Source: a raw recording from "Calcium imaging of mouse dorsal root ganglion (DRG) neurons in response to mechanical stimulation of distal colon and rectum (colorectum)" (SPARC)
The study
The authors keep DRGs (T12 to S1) connected ex vivo to the colorectum, stimulate it mechanically (distension, mucosal shear) and then chemically (acidic hypertonic solution, inflammatory soup), and record which sensory neurons respond and in which ganglia.

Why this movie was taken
It is one of many recordings, one ganglion and stimulus each, and was not chosen for what it shows. It films the T13 ganglion of a male mouse (14.8 weeks, saline group). VGLUT2 sensory neurons express GCaMP6f, brighter when calcium rises. The file name indicates mucosal shear, fluid flow along the colorectal lining; onset times are not recorded. Only a small share of a ganglion's neurons serve the colon. Top: widefield fluorescence, reduced in size. Bottom: same field, aligned, showing each spot's rise over baseline relative to its surroundings (black none, white 4%), lightly smoothed; it hides field-wide changes, and focus shifts, movement or debris can light it up. Rings or crescents there during shifts are probably dust. One contrast throughout. 175 frames, 0 to 34.8 s, one in 12 of 2100 kept, so brief events can be missed. The scale is not recorded, and the record's pixel size and frame rate don't fit this file.

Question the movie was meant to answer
Do any neurons in this ganglion change their calcium signal during the recording with colorectal mucosal shear, and if so where and when?

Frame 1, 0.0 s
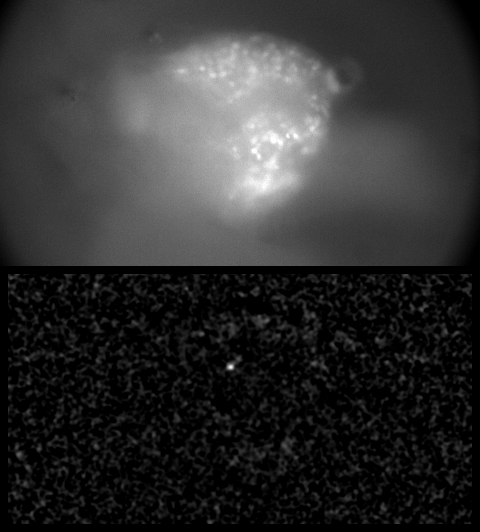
The T13 ganglion holds the cell bodies of sensory neurons whose axons reach the body wall and viscera, a few of them probably running to the colorectum. At a colonic ending, shear would open mechanically gated channels. If the depolarization fires spikes, these travel along the axon and can invade the soma, where voltage-gated calcium channels open and GCaMP6f brightens. GCaMP6f rises within tens of milliseconds and decays over several hundred or more, so a spike burst should appear as a quick rise and slower fall in one soma. The experiment asks which somata do this when fluid flows over the mucosa.

The labelled VGLUT2 neurons form one group along the ganglion's upper margin and another lower down, separated by a dimmer zone, probably axon bundles or out-of-focus tissue. Their resting brightness reflects GCaMP6f amount and focus as well as calcium, so bright cells need not be active.

Most of the ganglion is quiet, but one compact, soma-sized spot at the inner edge of the upper group is already above its baseline. It is probably a neuron with raised calcium, from spontaneous firing, earlier input or a stimulus already under way. A single frame cannot separate these, or exclude a small focus shift; its time course will help.

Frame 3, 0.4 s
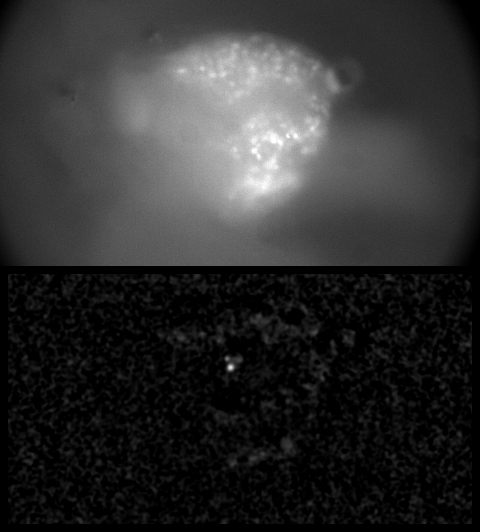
The first neuron keeps its calcium up: its soma-sized signal at the inner edge of the upper group stays bright and fixed in place through 0.4 s. A single brief burst should have begun to fade by now, so continued firing is the likelier reading, though a rise beyond the 4% display limit could hide an early decline.

A second, smaller and weaker spot appears right beside it between 0.2 and 0.4 s, probably a neighbouring neuron beginning to take up calcium. A dimmer patch on the other side was already faintly present. Neighbouring cells could share an input, fire independently or influence each other; in other DRG work, an active soma can depolarize its neighbours, partly through satellite glia. Nothing here separates these, or ties either cell to shear.

The faint, patchy rise along both neuron groups is broad and follows tissue structure, so it probably reflects slight movement or focus change rather than many neurons responding.

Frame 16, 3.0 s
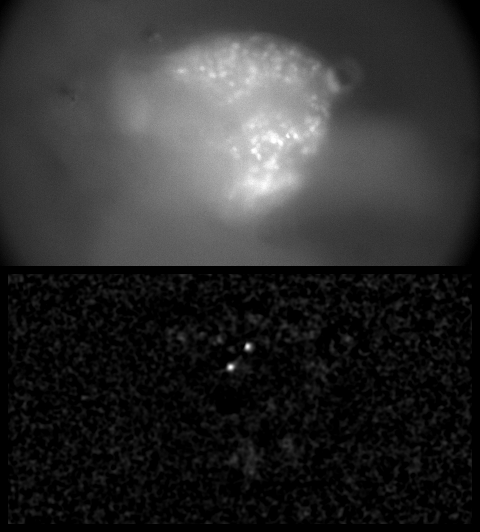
A second neuron has now joined the first: a soma in the upper group, a few cell widths from the first, rises weakly at about 1.0 s, falls back, then climbs from about 2.0 s, clear by 2.6 s and bright by 3.0 s. The main climb over most of a second is slower than GCaMP6f's response to one spike, so calcium is probably accumulating over a train of spikes. The neighbouring tissue does not brighten with it, which argues against a focus shift.

The first neuron stays bright throughout, which fits ongoing tonic firing or slow calcium clearance better than a single burst. The two cells' different timing suggests separate activation, though one driving the other cannot be excluded. Without an onset time, shear remains only a candidate cause.

The small spot beside the first neuron pulses twice, peaking at 0.6 and 1.4 s at the same fixed site, and is gone by about 2.6 s. Two brief rises in one place suit a third soma firing a few spikes at a time better than movement, though the signal is weak. Another soma-sized spot, elsewhere in the upper group, peaks near 1.8 s; with diffuse patches flickering along the upper margin, it stays a weak candidate.

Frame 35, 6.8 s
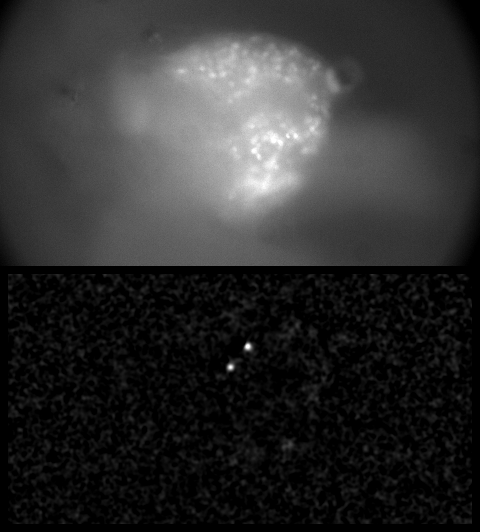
Both neurons hold their calcium up through 6.8 s. The second neuron, which took most of a second to rise, has now stayed bright for almost 4 s, so it joins the first as a cell with a sustained signal. Repeated spiking, with each spike reopening somatic calcium channels before the last load is cleared, is the likeliest cause; in similar DRG recordings single spikes stay separable up to about 4 Hz and merge into a raised level by 8 Hz (PMC6513768). Slow clearance by pumps and mitochondria could prolong it, and a large rise could decay for seconds while still above the 4% limit, so a steady firing rate cannot be inferred.

The small soma beside the first neuron pulses weakly again, at about 4.4 and 5.8 s, each time fading within about a second. These brief rises at one fixed site suit a few spikes at a time, set against its neighbour's sustained signal. Such different patterns side by side argue against activity simply spreading between them. No other soma clearly joins.

Sustained firing would suit slowly adapting endings under steady flow, but it would suit spontaneously active cells equally well. The faint patches in the lower group come and go without settling into a soma-sized rise, so they still look like slight tissue or focus movement.

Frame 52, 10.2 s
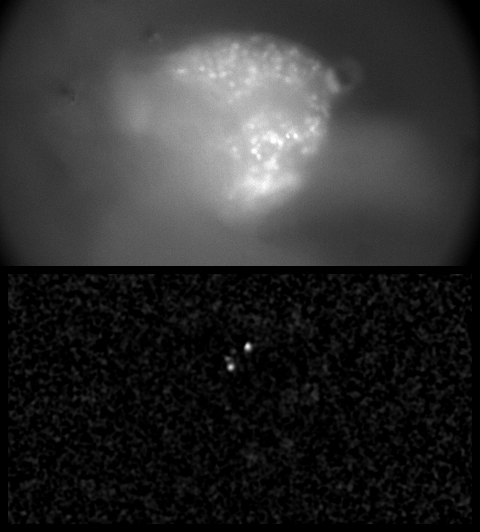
Both active neurons keep their calcium raised through 10.2 s, and the small soma beside the first neuron gives its strongest rise so far. After a slight flicker at about 8.2 s it is clear by 9.0 s, peaks at about 9.2 s and has roughly halved by 10.0 to 10.2 s. This is the same fixed site that pulsed weakly in the opening seconds and again near 4.4 and 5.8 s, so it is now a convincing third neuron. A short run of spikes could produce the rise and early decay, with pumps clearing the calcium before much accumulates.

Its position next to an active cell would also suit spread between neighbours, but it rises and falls while that neighbour stays nearly level, so simple coupling is unlikely. By 10.2 s another faint spot lies between the two bright cells, too weak to call.

In the lower group, a soma-sized spot at the edge grows from about 7 s and wavers up to 10.2 s. It is a weak candidate for another active cell. Activity therefore remains confined to a few cells, with no evidence yet linking them to shear.

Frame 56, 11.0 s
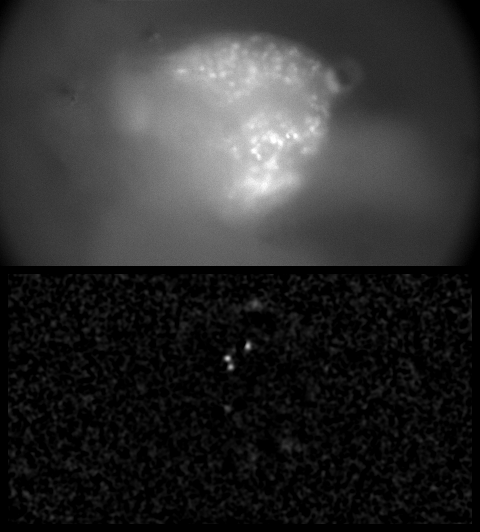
The third neuron loads calcium beside the first. Its soma, at about half its earlier peak at 10.0 to 10.2 s, climbs from about 10.4 s and by 11.0 s is at least as bright as the first neuron. A few spikes followed by a denser train could produce this pattern, each spike adding calcium faster than pumps remove it.

The first two neurons dim by about a quarter to a third as the third climbs, probably because their firing slows or pauses and clearance gains. A bright new neighbour could slightly lower the first neuron's signal through the local background correction, but the second neuron lies too far away for that. Slight movement may contribute, since diffuse patches flicker along the ganglion's upper margin, but the third soma's steady, fixed rise makes movement an unlikely full explanation. The opposite trends also argue against one common drive, though colonic endings can adapt differently to the same flow.

The faint spot at the edge of the lower group dips and returns by 11.0 s at the site where it has wavered since about 7 s. Its return strengthens the case for a weakly active cell there.

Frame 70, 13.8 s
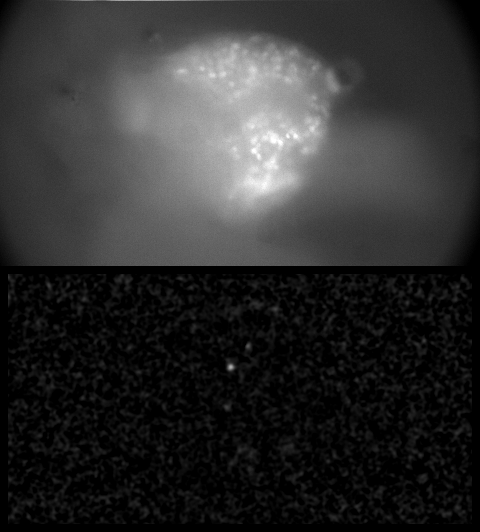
The three active neurons now part ways. In the adjacent pair, the soma nearer the ganglion's upper margin stays bright through 12.8 s, is down to about a third by 13.4 s and is almost gone at 13.8 s, while its partner stays bright or gains slightly. So abrupt a fall fits firing that stopped, after which pumps and buffers cleared the calcium. It also favours continued spiking over slow clearance for that cell's earlier plateau. Focus loss should have dimmed the partner too, whose centre lies only about one and a half soma widths away, though losing a bright neighbour could slightly lift the partner's signal through the local background correction.

The second neuron continues the decline it began at about 10 s, interrupted by a partial rebound near 12.4 s, and is faint by 13.8 s. Its firing probably tapers, with one last bout, rather than stopping outright. These different endings argue against tight coupling within the group, and without an onset time they could be adaptation to flow or pauses in spontaneous firing.

The faint spot at the lower group's edge has kept its place since about 7 s and peaks near 13.0 s, so it is a credible, weakly active fourth cell.

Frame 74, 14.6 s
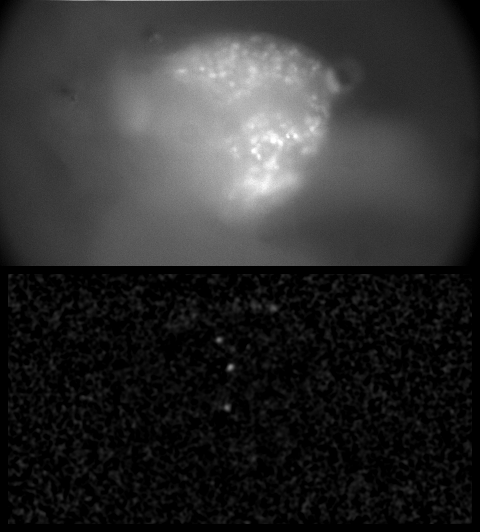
Activity is passing to other neurons. The second neuron finishes its decline and is close to baseline by 14.6 s, as expected if firing has nearly ended and pumps have restored resting calcium. The remaining cell of the adjacent pair stays bright, so it is probably still firing.

A different soma within the upper group emerges at about 14.2 s and is clear by 14.4 s. It occupies the site that lit weakly near 1.8 s, and a second appearance at a fixed site makes it a better candidate for an intermittently active cell. The weakly active cell at the lower group's edge brightens over the same few tenths of a second, after a dip at about 13.8 s. Both signals are compact and fixed in place, which suits spike-driven calcium entry. Their near-coincident rise could reflect a common input such as shear, or chance.

Slight tissue movement is a rival explanation, because light and dark patches appear along the upper margin at the same time. A spot there, brightest around 14.2 to 14.4 s and already weaker, is therefore the least certain. Whether the new signals persist will help decide.

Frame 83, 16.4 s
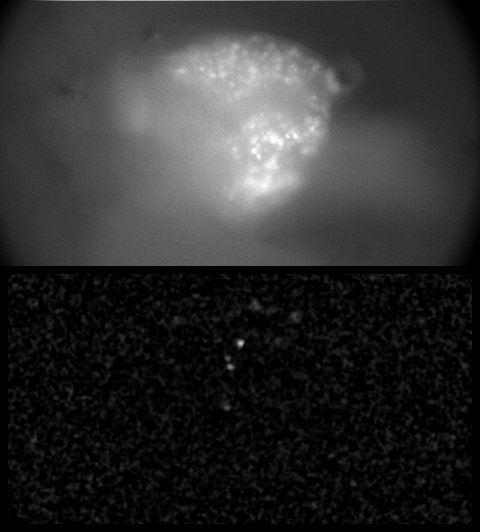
Activity keeps moving among a few neurons. A soma in the upper group that has been nearly silent loads with calcium: it is faint from about 15.2 s, clear by 15.8 s and the brightest cell at 16.4 s. It lies beside the second neuron, its centre about one and a quarter soma widths away, and both sites are faintly lit as separate spots at 15.2 s, so this is a neighbour and not the second neuron restarting. A new spike train would explain a climb over about a second. It rises only after the second neuron has fallen close to baseline, which argues against simple fast coupling between them.

The quieter member of the adjacent pair pulses weakly again, peaking at about 16.2 s, probably from a few spikes as before.

The soma that emerged at 14.2 s fades from about 15.2 s and is nearly gone by 16.4 s, as expected of a short burst followed by calcium clearance. The lower group's cell weakens slightly but holds its position, and the pair's bright member dims modestly.

On-and-off firing in separate cells suits spontaneous activity or irregular responses to flow. The patches along the upper margin stay diffuse and shift, so movement remains their likelier cause.

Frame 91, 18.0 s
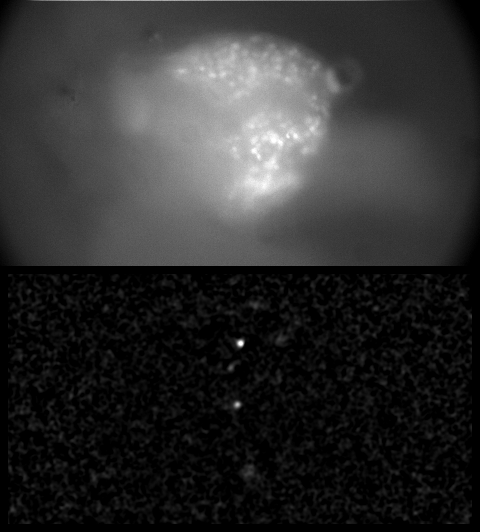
The lower group now shows a handover between two neighbouring neurons. Beside the weak cell at the group's edge, a second soma is faint at 16.6 to 17.0 s, clear by 17.4 s and bright from 17.8 s, while the original cell fades to a trace. Both are visible together for several tenths of a second, so they are probably two cells rather than one shifting. A new spike train in one and calcium clearance in the other would explain it; interaction between them is possible but untested here.

The newly active upper-group neuron beside the second neuron's site gains further calcium and reaches the display limit by about 17.0 s, so its firing is a sustained bout. The second neuron itself stays at baseline. Both members of the adjacent pair decline, the weaker one disappearing, which suits the few spikes I suggested.

A diffuse patch wider than a soma appears near the ganglion's lower end around 17.8 s. It could be a deeper, out-of-focus neuron or tissue movement. Such opposite trends argue against one uniform drive, and shear remains unproven.

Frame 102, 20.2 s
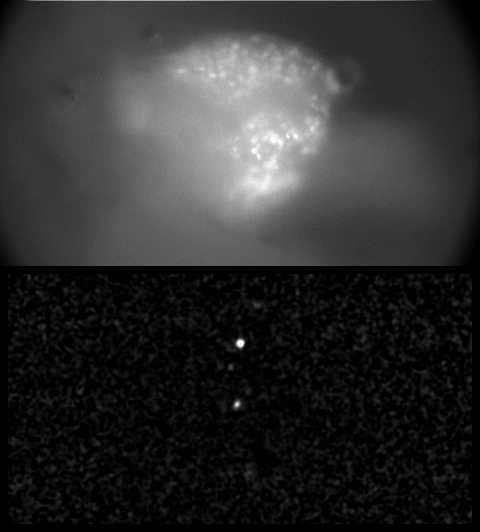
The ganglion settles into a pattern in which two neurons carry most of the activity. The bright upper-group neuron stays at the display limit throughout, and its saturated core is wider by 20.2 s, so its calcium is still climbing. This bout has lasted over 4 s with no sign of decay, which suggests that spiking still brings calcium in at least as fast as pumps remove it.

The newer soma at the lower group's edge holds a clear signal for more than 2 s and ends slightly brighter, so it is now a sustained responder rather than a brief one. In the adjacent pair, the first neuron fades to a faint trace, as expected if its firing has nearly stopped, while the third gives another weak pulse at about 18.4 s and falls silent again. That cell keeps firing in short bouts while its neighbours hold long ones.

The diffuse patch near the ganglion's lower end weakens slowly and is barely visible by 20.2 s, beside a newly darkened area; that pairing favours slight tissue movement over a deep neuron. The two sustained cells could be following steady flow or firing spontaneously.

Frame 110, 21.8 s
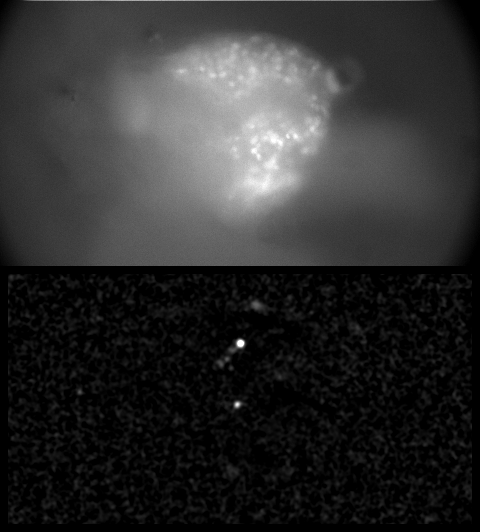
A row of weakly active somata appears beside the bright upper-group neuron. As that soma stays at the display limit, a faint, beaded line emerges by 20.8 s and shows again at 21.8 s, running obliquely toward the adjacent pair and the dim zone that I took to hold axon bundles. It resolves into separate soma-sized spots: one next to the bright soma, the third neuron at its usual site, and a new cell just beyond the pair that loads from about 20.6 s and then holds a modest signal.

The middle bead brightens only when the third neuron pulses, at about 20.6 s and again by 21.8 s, and at those moments the spots join into a line. Calcium does enter sensory axons during spike trains, so a stem axon could look similar, but a filled axon should not light its middle independently of its ends. Slight movement stays possible for the faintest bead, because the broad upper-margin patch brightens by 21.8 s beside a darkened band.

The lower group's neuron holds its signal, while the first neuron stays a faint trace. Three further weak cells could be drifting spontaneous activity or late recruitment by flow, and shear still cannot be separated from spontaneous firing.

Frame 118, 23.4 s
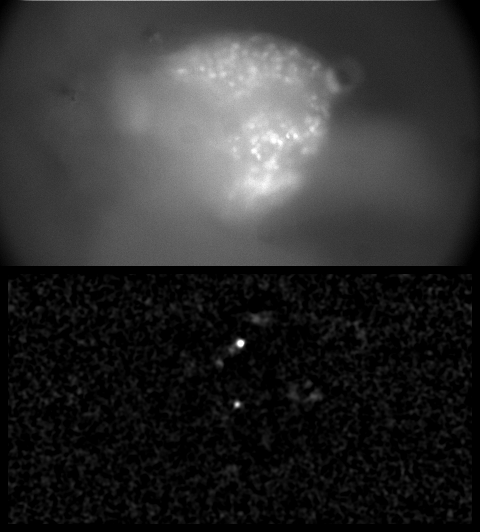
The same two neurons carry most of the activity. The bright upper-group neuron stays at the display limit, now for over 6 s, and the lower group's cell holds its signal, so continued spiking in both remains the likeliest cause.

The beaded row thins because the third neuron's pulse ends: it peaks at about 22.0 s and is back near baseline by 23.0 s, leaving one spot beside the bright soma and another near the adjacent pair. Those two keep a modest, steady signal on their own, as separate weakly active cells would, and as one filled axon would not. The spot near the pair is therefore a new cell that has joined and stayed for more than 2 s. The first neuron, raised since the recording began, reaches baseline by about 23.2 s, so its long bout has ended.

The upper-margin patch weakens by about 22.6 s, and another appears at a slightly different place at 23.4 s, together with a broken, crescent-like cluster near the lower group's outer edge. Their sudden, simultaneous appearance favours movement, perhaps with dust, over calcium entry.

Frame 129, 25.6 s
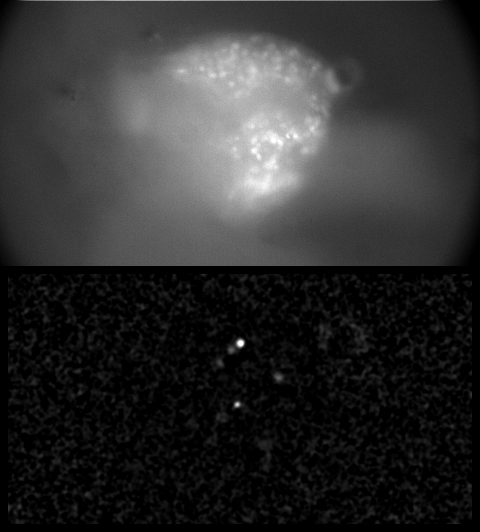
A further neuron is probably starting to load calcium, this one at the lower group's inner edge, facing the dim zone. Its compact spot emerges at about 24.2 s, wavers until 24.8 s, then climbs to its brightest near 25.6 s without shifting. Sparse spikes followed by denser firing would explain this slow, uneven rise. A darkened area beside it keeps slight movement possible, so persistence will matter.

The bright upper-group neuron and the lower group's sustained cell keep their calcium raised, so the newcomer adds to their activity rather than replacing it, and its late start argues against a single synchronous drive. The bright neuron still saturates the display, but its underlying signal has begun to fall from a peak at about 21 to 22 s, so its firing has probably started to slow.

The two weak, soma-sized spots, one beside the bright neuron and one near the now silent adjacent pair, hold their places, as separate weakly active neurons would. The upper-margin patch and crescent-like cluster vanish by 23.8 s, supporting movement. Shear remains unproven as the cause.

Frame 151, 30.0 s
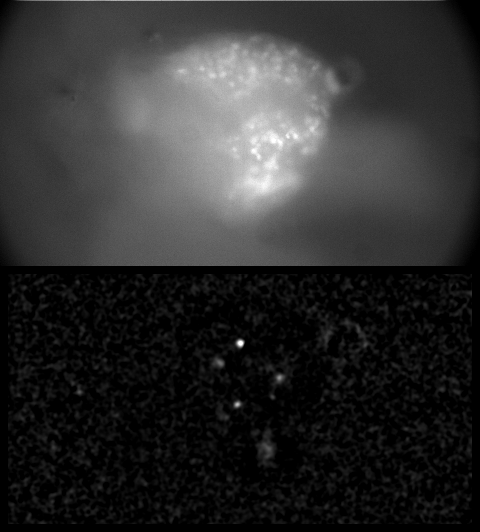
A neuron in the lower group fires what is probably a single burst. A few cell widths from the recent newcomer, its small soma is faint from about 27.4 s, peaks at 28.4 to 28.6 s, has halved by 29.2 s and is a trace by 30.0 s. A rise and fall of about a second each suits a short train of spikes followed by calcium clearance, and its compact, fixed shape makes movement less likely.

The newcomer dips slightly at about 26.4 and 27.6 s, then recovers and is brighter by 30.0 s, so sustained, uneven firing is now more credible. The bright upper-group neuron and the lower group's sustained cell also stay active.

The two weak upper-group spots diverge. The one beside the bright neuron fades by 28.6 s, while the one near the adjacent pair gains calcium and stays raised. The line between them returns briefly at about 27.0 s, when the third neuron's site pulses weakly. That favours separate cells.

The broad patch at the ganglion's lower end grows beside a darkened area as a crescent, probably dust, sharpens at the margin. Tissue movement explains this better than spiking. No shared onset points to shear.

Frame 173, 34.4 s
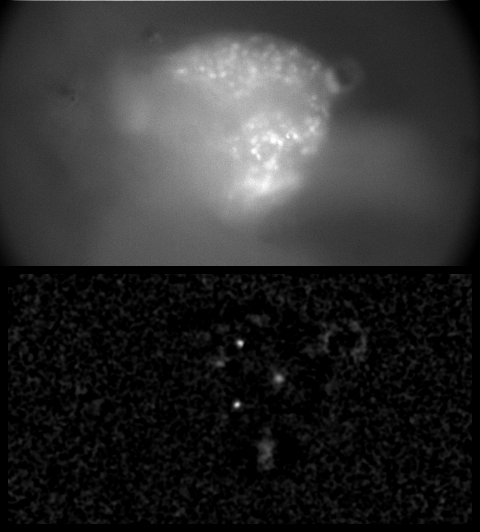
The same few neurons stay active near the end of the recording, but the balance between them shifts. The bright upper-group neuron, at or near the display limit since about 17 s, dips at 30.8 s, recovers, then shrinks to a smaller, dimmer core from 33.0 s, probably because its firing slows and pumps gain on calcium entry. The lower group's inner-edge newcomer, by contrast, has levelled off since about 30 s at a somewhat lower signal, so it is now a sustained responder, about 10 s after it emerged. The cell near the adjacent pair is steady until about 34 s, then weakens and smears slightly. The third neuron's site flickers again at about 32.2 and 33.6 s.

Some of this dimming could be drift: the dust ring becomes more complete and an upper-margin patch returns. Against that, the lower group's older sustained cell keeps both its brightness and its compact size, so a general loss of focus is unlikely.

So a few neurons in both groups do change calcium, at staggered times. That fits spontaneous or irregular firing as well as responses to shear; without an onset time neither can be chosen.

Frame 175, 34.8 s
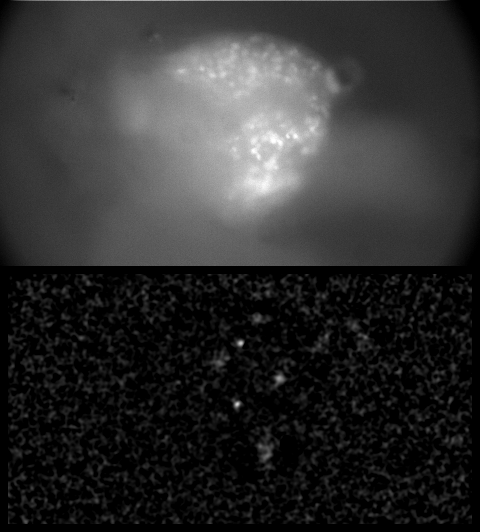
The ganglion's activity does not clearly change in these last 0.4 s. The bright upper-group neuron and the lower group's two sustained cells still hold raised calcium as the recording ends, so spiking probably continues in all three, and the bright neuron's decline is incomplete. The weaker cell near the adjacent pair is also still raised. The third neuron's site may flicker once more at about 34.6 s, and the patch at the upper margin becomes slightly more compact, but both are too weak and late to judge. The dust ring breaks up in the final frame while the background grows grainier, so small dimming there says nothing about calcium.

Over the whole recording, then, a handful of VGLUT2 neurons changed calcium: early on mainly in the upper group, with one weak lower-group cell from about 7 s, and later in both. Their separate starts and pauses suggest independent firing rather than one synchronous volley. Irregular responses to colonic flow remain possible, but a stimulus time or a no-flow control would be needed to distinguish them from spontaneous activity.

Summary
The T13 ganglion houses sensory neurons whose spikes, started at peripheral endings or in the neuron itself, can open somatic calcium channels and brighten GCaMP6f. Most labelled neurons showed no clear change, while about ten soma-sized sites rose and fell separately, the clearest by about 5–11% over their surroundings. One upper-group soma was raised from 0.0 s and faded slowly, reaching baseline by about 23 s. A second rose at 2–3 s and declined from about 10 to 14 s. A third, about one and a half soma widths from the first, pulsed briefly and repeatedly, with one longer bout at about 9–13 s.

A lower-group cell was weakly active from about 7 to 18 s. A neighbour of the second neuron rose from about 15 s, peaked near 21–22 s and roughly halved by 34.8 s. A lower-group cell beside the weak one persisted from about 17 s, a weak upper-group cell joined at about 20.6 s, another lower-group cell built up after 24 s, and one gave a single burst near 28.5 s. Repeated spiking balanced by calcium clearance is the likeliest mechanism, though spikes were not recorded.

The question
Partly answered. Several neurons in both groups probably change their calcium, at the staggered times above. The compact, fixed signals are the convincing ones; the tissue moved too little as a whole to carry one spot to the next. The upper-margin and lower-end patches and the crescent probably reflect movement or dust. The movie cannot show that shear caused any of this: onset is unknown, one cell was raised from the first frame, and starts were staggered. In a recording of the same focal plane labelled as distension, the third neuron again pulses, and the lower-group cell still raised at the end here is raised from the start and fades later. For those two, activity does not depend on shear alone, and spontaneous firing is the likelier reading. For the others the cause stays open.

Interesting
1. Activity seems to pass between neighbouring somata: from the second neuron to its neighbour at about 14–16 s, and between two lower-group cells at about 17–18 s. This could mean local interaction, perhaps through satellite glia, or coincidence. Confidence is low: other neighbours changed independently, and dye coupling from DRG neurons to other cells was absent in 3-month-old mice (PMC9916822), close to this animal's age. Full-rate imaging, then gap-junction block, would test it.

2. Some somata hold calcium up for many seconds while the third neuron fires in brief pulses beside them. The plateaus could be firing too fast for GCaMP6f to resolve, since spikes separable at 4 Hz merge by 8 Hz (PMC6513768), or slow clearance, or discharge caused by dissection. Confidence is high that the signals persist, low on the cause. Simultaneous electrical recording, with lidocaine applied first to the nerve and then to the ganglion, could locate the source.

3. The first and second neurons and the second's bright neighbour change here but stay quiet in the same-plane distension recording. Mucosal afferents, which answer shear but not distension (PMC6513768), would do this, but so would spontaneous cells that happened to be silent. Confidence is low. Repeated timed flow and no-flow trials, with colonic retrograde labelling, would separate them.

